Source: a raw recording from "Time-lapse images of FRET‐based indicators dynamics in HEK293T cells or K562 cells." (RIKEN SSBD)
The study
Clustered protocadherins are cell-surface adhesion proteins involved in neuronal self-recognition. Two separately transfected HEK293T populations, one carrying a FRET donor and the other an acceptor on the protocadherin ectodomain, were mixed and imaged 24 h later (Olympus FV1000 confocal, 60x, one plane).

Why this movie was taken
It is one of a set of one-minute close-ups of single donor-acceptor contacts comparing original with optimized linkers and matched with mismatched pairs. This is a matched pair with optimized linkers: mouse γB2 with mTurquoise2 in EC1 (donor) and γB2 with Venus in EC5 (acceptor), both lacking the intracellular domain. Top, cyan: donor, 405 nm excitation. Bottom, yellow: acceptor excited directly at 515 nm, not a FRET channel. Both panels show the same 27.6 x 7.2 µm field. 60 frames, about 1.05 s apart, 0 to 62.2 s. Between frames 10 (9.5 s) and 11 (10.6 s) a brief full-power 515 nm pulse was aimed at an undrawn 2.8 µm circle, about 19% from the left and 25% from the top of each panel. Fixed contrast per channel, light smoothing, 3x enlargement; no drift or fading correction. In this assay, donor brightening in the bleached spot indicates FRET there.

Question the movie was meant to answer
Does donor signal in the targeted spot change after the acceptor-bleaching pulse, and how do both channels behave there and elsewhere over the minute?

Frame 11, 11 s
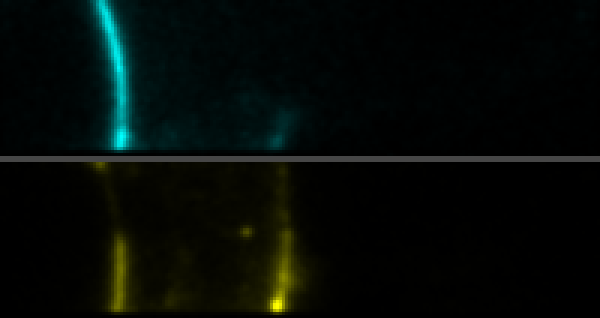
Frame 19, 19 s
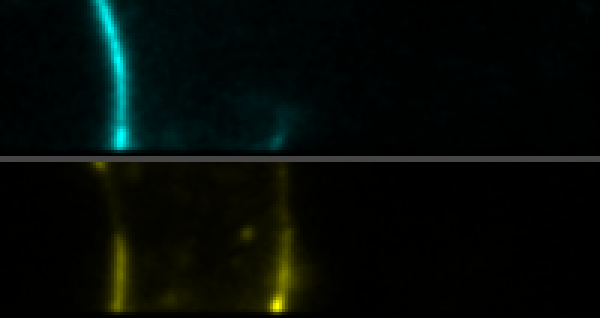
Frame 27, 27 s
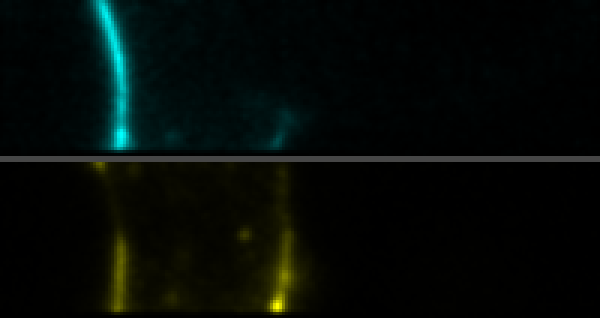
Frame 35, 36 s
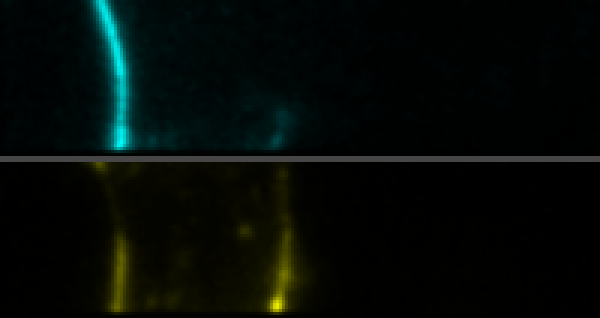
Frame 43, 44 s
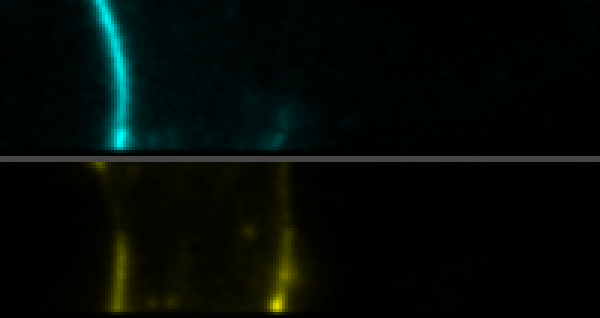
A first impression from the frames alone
Venus-γB2 lacking its intracellular domain barely mixes along the contact for about 52 s. Frames: the Venus gap stays open, its lower border shifts or softens by no more than about 0.15 µm, and the small Venus remnant above the gap stays in place. Inference: effective diffusion is near 0.001 µm²/s, far below that of a free membrane protein. The background predicts binding but not near-immobility, and these proteins have no intracellular domain to anchor them. Trans and cis bonds may form an almost solid array, though fast rebinding in a dense array could give the same result. The donor in the gap also stays bright, so little fluorescent acceptor arrives. Gradual Venus fading could hide slight refilling.

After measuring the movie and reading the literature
Cell-border protocadherin hardly moves for fifty seconds
In five of five movies, a patch of fluorescent protocadherin bleached dark at a cell border was not visibly refilled over the next 50 seconds, even though the protein lacks its inner part, and in two of the five no binding to the labelled partner opposite could be detected.

Tests that could not be run come first: there is no movie of a cis or trans mutant, of full-length protein, of a sharply bleached free membrane, or of an unpulsed contact. What holds the protein is therefore untested.

Protocadherin gB2 without its intracellular domain has lost the obvious means of anchoring inside the cell. Yet in 5 of 5 movies the Venus gap bleached into a contact fails to refill, with fade-corrected recovery between -2.6% and +1.0%. Gap-core recovery alone is blunt and mainly excludes diffusion of about 0.02 um2/s or faster. The border is sharper evidence: letting the first post-pulse profile diffuse gives 0 to 0.0013 um2/s, and in the main movie the same fit recovers synthetic motion from 0.001 to 0.1. Against strict immobility, the border width grows significantly at 4 of 6 borders, giving up to 0.0043 um2/s with an upper bound of 0.0069. In the main movie the midpoint drifts away from the gap, which diffusion does not explain. The first reader's figure near 0.001 stands as an order of magnitude. The cells are not fixed, since vesicles move while the contact drifts 0.05 um.

The interpretation is weaker. Two of the five movies pair molecules that should not recognise each other. There the donor barely brightens (x1.05-1.06, against x1.40-1.56 in the three matched pairs), yet Venus is equally slow. In one of these, the single outer border that could be examined also keeps its bleach gradient, though that gradient is broad and an unlabelled cell may touch it. Binding to the matched labelled partner is thus not shown to be the cause. Self-assembly on one cell, crowding, trapping, rebinding and pulse damage remain. Contact texture in an unbleached stretch persists to about frame 42 but its correlation falls to 0.73 at the end. Off-contact haze, the only mobile comparison, recovers 47, 53, 22 and 3% in four movies, so it is a poor control.

The source paper (PMC8593154) used these bleaches to measure FRET. By its caption, Fig 2d plots Venus over time, so a flat trace is probably printed, but mobility is not discussed. Nearest in print are the ordered zigzag of gB4 lacking its intracellular domain (PMC11830823) and the ectodomain-dependent immobility of Celsr1 (PMC7857726); tailless E-cadherin instead becomes more mobile (PMC4728362). What is left as new is the mobility limit and its equality in FRET-negative contacts. It is a new case of a known kind, with the cause open. EC6 cis mutants, trans mutants, sparse expression and a sharp bleach on a free border, followed for 10-30 min, would decide.

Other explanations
1. Trans plus cis array as the first reader proposed, about 20%. For: FRET in matched pairs, ordered arrays known for gB4. Against: 2 of 2 mismatched contacts without FRET are equally immobile. It could survive if lack of FRET does not mean lack of binding; aggregation data in PMC8593154 argue against that.
2. Fast rebinding in a dense array, about 15%. Not separable from a solid array here.
3. Crosslinking or damage by the full-power pulse, about 15%. Against: bead texture on the unbleached half of 190417_09 keeps a correlation of 0.92-0.965 with the first frames to about frame 42. For, or unresolved: it falls to 0.73 by the end (fading or real change, not separated), and before the pulse it was followed for only 10 frames. No unpulsed movie exists.
4. Imaging artefact, under 5%. Fading corrected; contact drift 0.05 um; vesicles move; photoswitching back would add false recovery, not hide it.
5. Generally slow membrane, about 5%. Transferrin receptor in HEK293T recovers with t1/2 of about 12.4 for a 1 um radius spot within a 60 s experiment (PMC6026700), far faster, but not measured in these cells.

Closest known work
PMC11830823 (opened), nearest in protein: gB4 lacking its intracellular domain forms a stable ordered zigzag at HEK293 contacts; full-length does not. Differs: static EM, no match for FRAP or diffusion.
PMC7857726 (opened), nearest in behaviour: Celsr1 is 13.6% mobile at borders over 5 min, 50.7% in the Crsh mutant, 74.7% without most of the ectodomain; 39% at free edges. Differs: protein with its tail, keratinocytes, mutants tested.
PMC4728362 (opened): tailless E-cadherin loses its specific immobile fraction and recovers faster; the opposite.
PMC6026700 (opened): mobile membrane protein in HEK293T.
PMC3847041 (N-cadherin cis/trans interfaces; abstract only).
Left as new: a mobility limit for a clustered protocadherin lacking its intracellular domain, and its equality in FRET-negative contacts.

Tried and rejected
Refilling masked by fading: corrected, not found. Fixed cell or drift: rejected. Haze recovery in 190415_05 taken as contact recovery: it lies off the contact. Haze as a uniform mobile control: rejected, since it recovers 47, 53, 22 and 3% in four movies and may be internal membrane. Perfect immobility: rejected, since widths grow at 4 of 6 borders. Immobility specific to FRET-positive contacts: rejected in 2 of 2 mismatched movies.
Could processing have made it? One confocal plane, no projection. The 0.8-pixel smoothing (about 0.11 um) and 3x enlargement are identical in every frame: they blur the border but cannot keep a gap open. Perpendicular averaging would keep refilling visible. Fixed 8-bit contrast clips few pixels, outside the gaps. All 60 frames were used.

